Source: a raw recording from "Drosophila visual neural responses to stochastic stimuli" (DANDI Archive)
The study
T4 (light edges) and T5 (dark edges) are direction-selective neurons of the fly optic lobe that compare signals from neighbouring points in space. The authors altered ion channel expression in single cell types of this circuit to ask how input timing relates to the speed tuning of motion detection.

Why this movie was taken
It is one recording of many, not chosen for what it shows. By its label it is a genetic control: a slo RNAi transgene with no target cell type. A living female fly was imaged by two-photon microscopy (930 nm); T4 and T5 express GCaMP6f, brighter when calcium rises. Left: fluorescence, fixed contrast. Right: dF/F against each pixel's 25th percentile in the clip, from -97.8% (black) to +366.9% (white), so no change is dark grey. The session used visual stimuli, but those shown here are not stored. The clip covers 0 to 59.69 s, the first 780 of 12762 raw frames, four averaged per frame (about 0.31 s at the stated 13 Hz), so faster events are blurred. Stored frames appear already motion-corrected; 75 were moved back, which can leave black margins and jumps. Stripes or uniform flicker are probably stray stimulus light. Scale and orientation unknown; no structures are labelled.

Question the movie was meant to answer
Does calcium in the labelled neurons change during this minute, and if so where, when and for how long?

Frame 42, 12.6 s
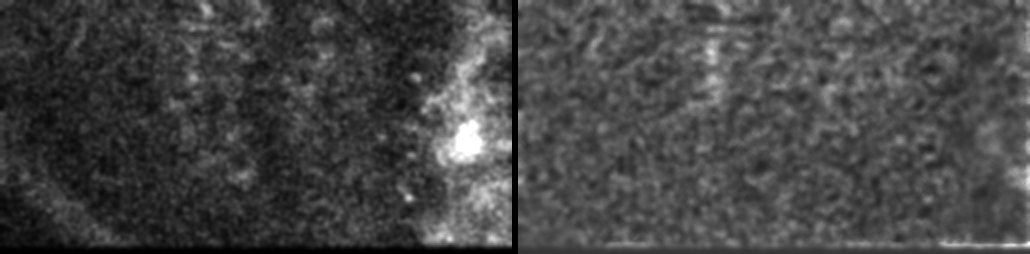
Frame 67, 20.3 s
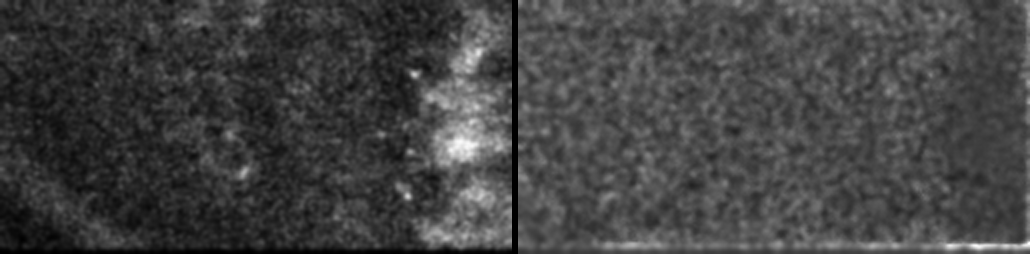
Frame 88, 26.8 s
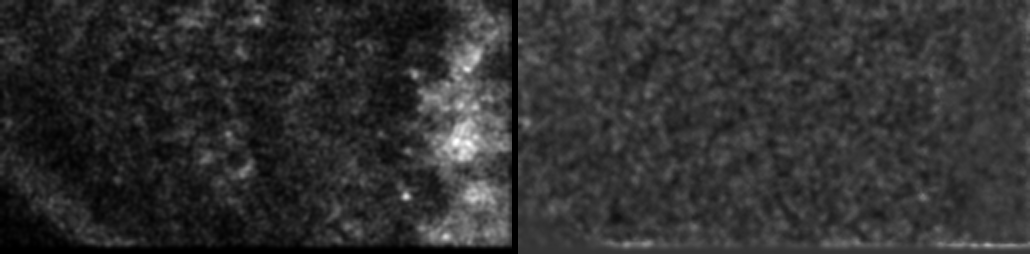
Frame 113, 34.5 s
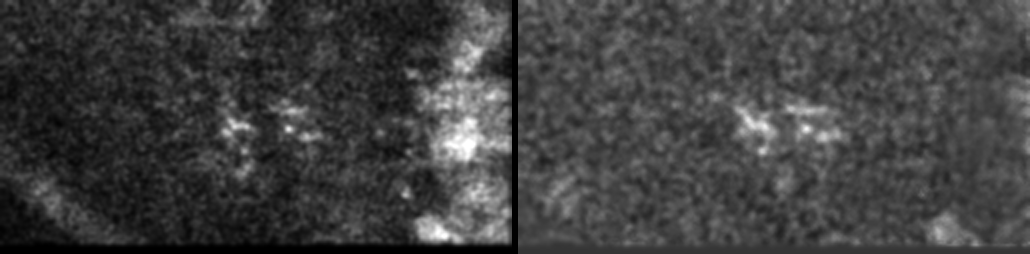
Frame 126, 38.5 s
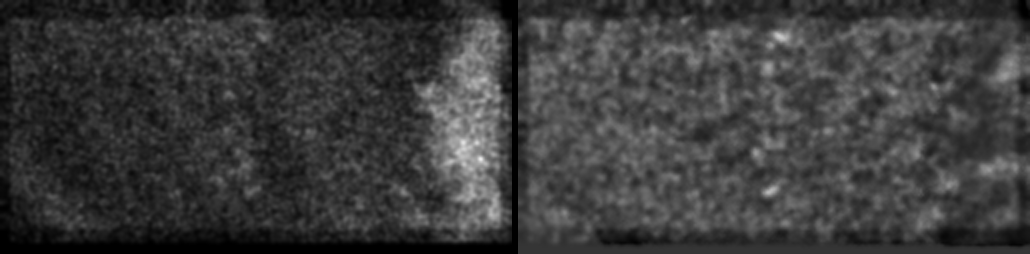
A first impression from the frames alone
Dense band may respond only to brightening and to both directions, as T4 dendrites in the medulla would. Seen, with sizes from the notes: the main clump rises about a third at 12.9 s and about a fifth at 33.8 s, and the margin patch nearly 80% at 34.5 and 59.1 s. All fall in bouts with rising glow (one, three, five), and these include both directions. No secure band rise accompanies darkening bouts two and four. In bout three the clump leads the patch, the order expected if activity crosses the band in the same direction as in the strips. Established: T4 dendrites of all four subtypes overlap in medulla layer 10 and favour bright edges. Inference: the band may be T4 dendrites and the strips mixed T4/T5 terminals, which would explain why the band is selective for polarity but not direction. Modest dF/F could reflect high resting brightness and overlap of responding and silent arbors. Caveats: few events, a doubtful patch at 21.5 s as the display darkened, and brain displacement during bout four.

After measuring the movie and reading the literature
Bright band responds, but is probably cell bodies
In one fly, parts of a bright band beside the motion-sensing layers lit up as bright edges passed and hardly at all during the one usable dark edge, but the band is probably a layer of cell bodies, and a fainter strip on the other side fits the input layer that the first reader had in mind.

T4 cells report moving bright edges and T5 cells dark ones. Their dendrites lie apart (T4 in medulla layer 10, T5 in the lobula), their terminals share the lobula plate, and their cell bodies share the plate's cortex (PMC6797552). The first reader proposed that a dense band responding only to brightening is the T4 dendrite layer.

Limits first. Nothing here labels a structure or gives a scale, no T4-only driver is available, and only one of two dark sweeps is usable: in bout 4 the field moved up to 13 px. The clip ends before bout 5 should reach the main clump. No other movie securely repeats the dense-band response (0 of 5).

Seen. The main clump rises in 2 of 2 testable bright bouts (about 28% and 18%), and the margin patch in 3 of 3, strongly in two (79% and 62%) and weakly in bout 1. In dark bout 2 both change by 2%. Measured shifts cannot produce this. Bouts 1 and 5 run opposite to bout 3.

The band as a whole is not bright-only. Of 53 tiles, 29 and 28 responded in bright bouts 1 and 3 and 7 in dark bout 2; a lower clump leaned to the dark, though its baseline wanders.

The identification is probably wrong. A faint diagonal band on the other side of the strips rises here in bright bouts of both directions and not clearly in dark ones, except that with a distant background the bout 2 value reached its noise limit. The matching band in two other flies, both with CT1 manipulated, rose 171% and 203% against 17% and 14%, and 70% and 110% against 26% and 17%. A third fly was mixed, and the strips of the two clear flies were bright-biased as well, so polarity alone is weak evidence. Direction is stronger: overlapping T4 dendrites should respond to both directions in the same places. In the diagonal bands 20 of 20 and 24 of 26 bright-responding tiles did (r=0.95 and 0.75); in the dense band 18 of 39 did (r=0.25). With active fibres between diagonal band and strips, the order fits cortex, lobula plate, chiasm, layer 10.

Inferred: the dense band is mainly cell bodies or their fibres (70%); dendrites 15%. Against this, the main clump and patch respond to opposite directions, which single tuned cells should not. Mechanism is untested.

Bright-preferring T4 dendrites imaged from a shared driver are in print (PMC10673857). What might be new, somatic signals in one fly, is unproved; the source paper could not be read.

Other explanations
1. First reader: dense band = T4 dendrites in M10, about 15%. FOR: main clump and patch prefer bright edges and respond to both directions; bout 3 order along the band. AGAINST: the rest is a direction mosaic (18 of 39 tiles both, r=0.25), a lower clump leans dark, and another band fits M10 better.
2. Another neuropil edge or fibre tract, about 10%. FOR: fine branches at the band margin near 56 s. AGAINST: lumpy mass beyond a dark gap.
3. Artefact, under 5% for bouts 1 and 3. In-plane shift and stray light excluded; focus is argued against by a steady neighbouring bright spot but not directly measured. It does explain the apparent changes in bout 4.
4. Small-sample bright bias: cannot be excluded. One usable dark sweep. Against it, strip totals here were balanced (OFF/ON 0.96 and 1.05), so clump and patch are more bright-biased than the strips in this minute.

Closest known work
Nearest, opened (passage): PMC10673857 imaged T4 dendrites in the medulla and T5 dendrites in the lobula from a shared driver; T4 ROIs preferred ON edges and T5 ROIs OFF. Same: the biology the first reader proposed, and what the diagonal band shows. Differs: jRGECO1a, identified neuropils, expanding discs to find ROIs. Left as new: at most, possible edge-driven signals in T4/T5 cell bodies, unproved here.
PMC6797552 (opened, passages): EM anatomy; T4/T5 somata in lobula plate cortex, T4 fibre to M10; no activity.
PMC5582866 (opened, passages): T4 ON, T5 OFF, four directions, recorded in the lobula plate.
PMC5047565 (opened, passages): T4/T5 axon terminals; returned passages described no soma or dendrite recordings.
PMC7069908 (opened, one passage): review; T4 links M10, T5 the lobula, to the plate.
Soma searches returned nothing on T4/T5 somatic calcium.

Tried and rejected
- In-plane motion: measured and simulated; cannot make the rises.
- Stray light: subtracted; the glow is slow, the rises brief and local.
- Data preparation: four-frame averaging can blur and lower brief rises but not create them on selected sweeps; the moved-back frames can create jumps and black margins, as in bout 4; the display ceiling hides clump peaks; the one-minute excerpt cuts off bout 5 and leaves one usable dark sweep, which could produce the apparent strict selectivity. The dF/F panel was not used.
- Bout 4 as a dark control, and clump silence in bout 5: rejected, not testable.
- 'Whole band is bright-only': rejected.
- Single-frame rises at frames 59, 75, 86 in several clumps: not counted as responses.

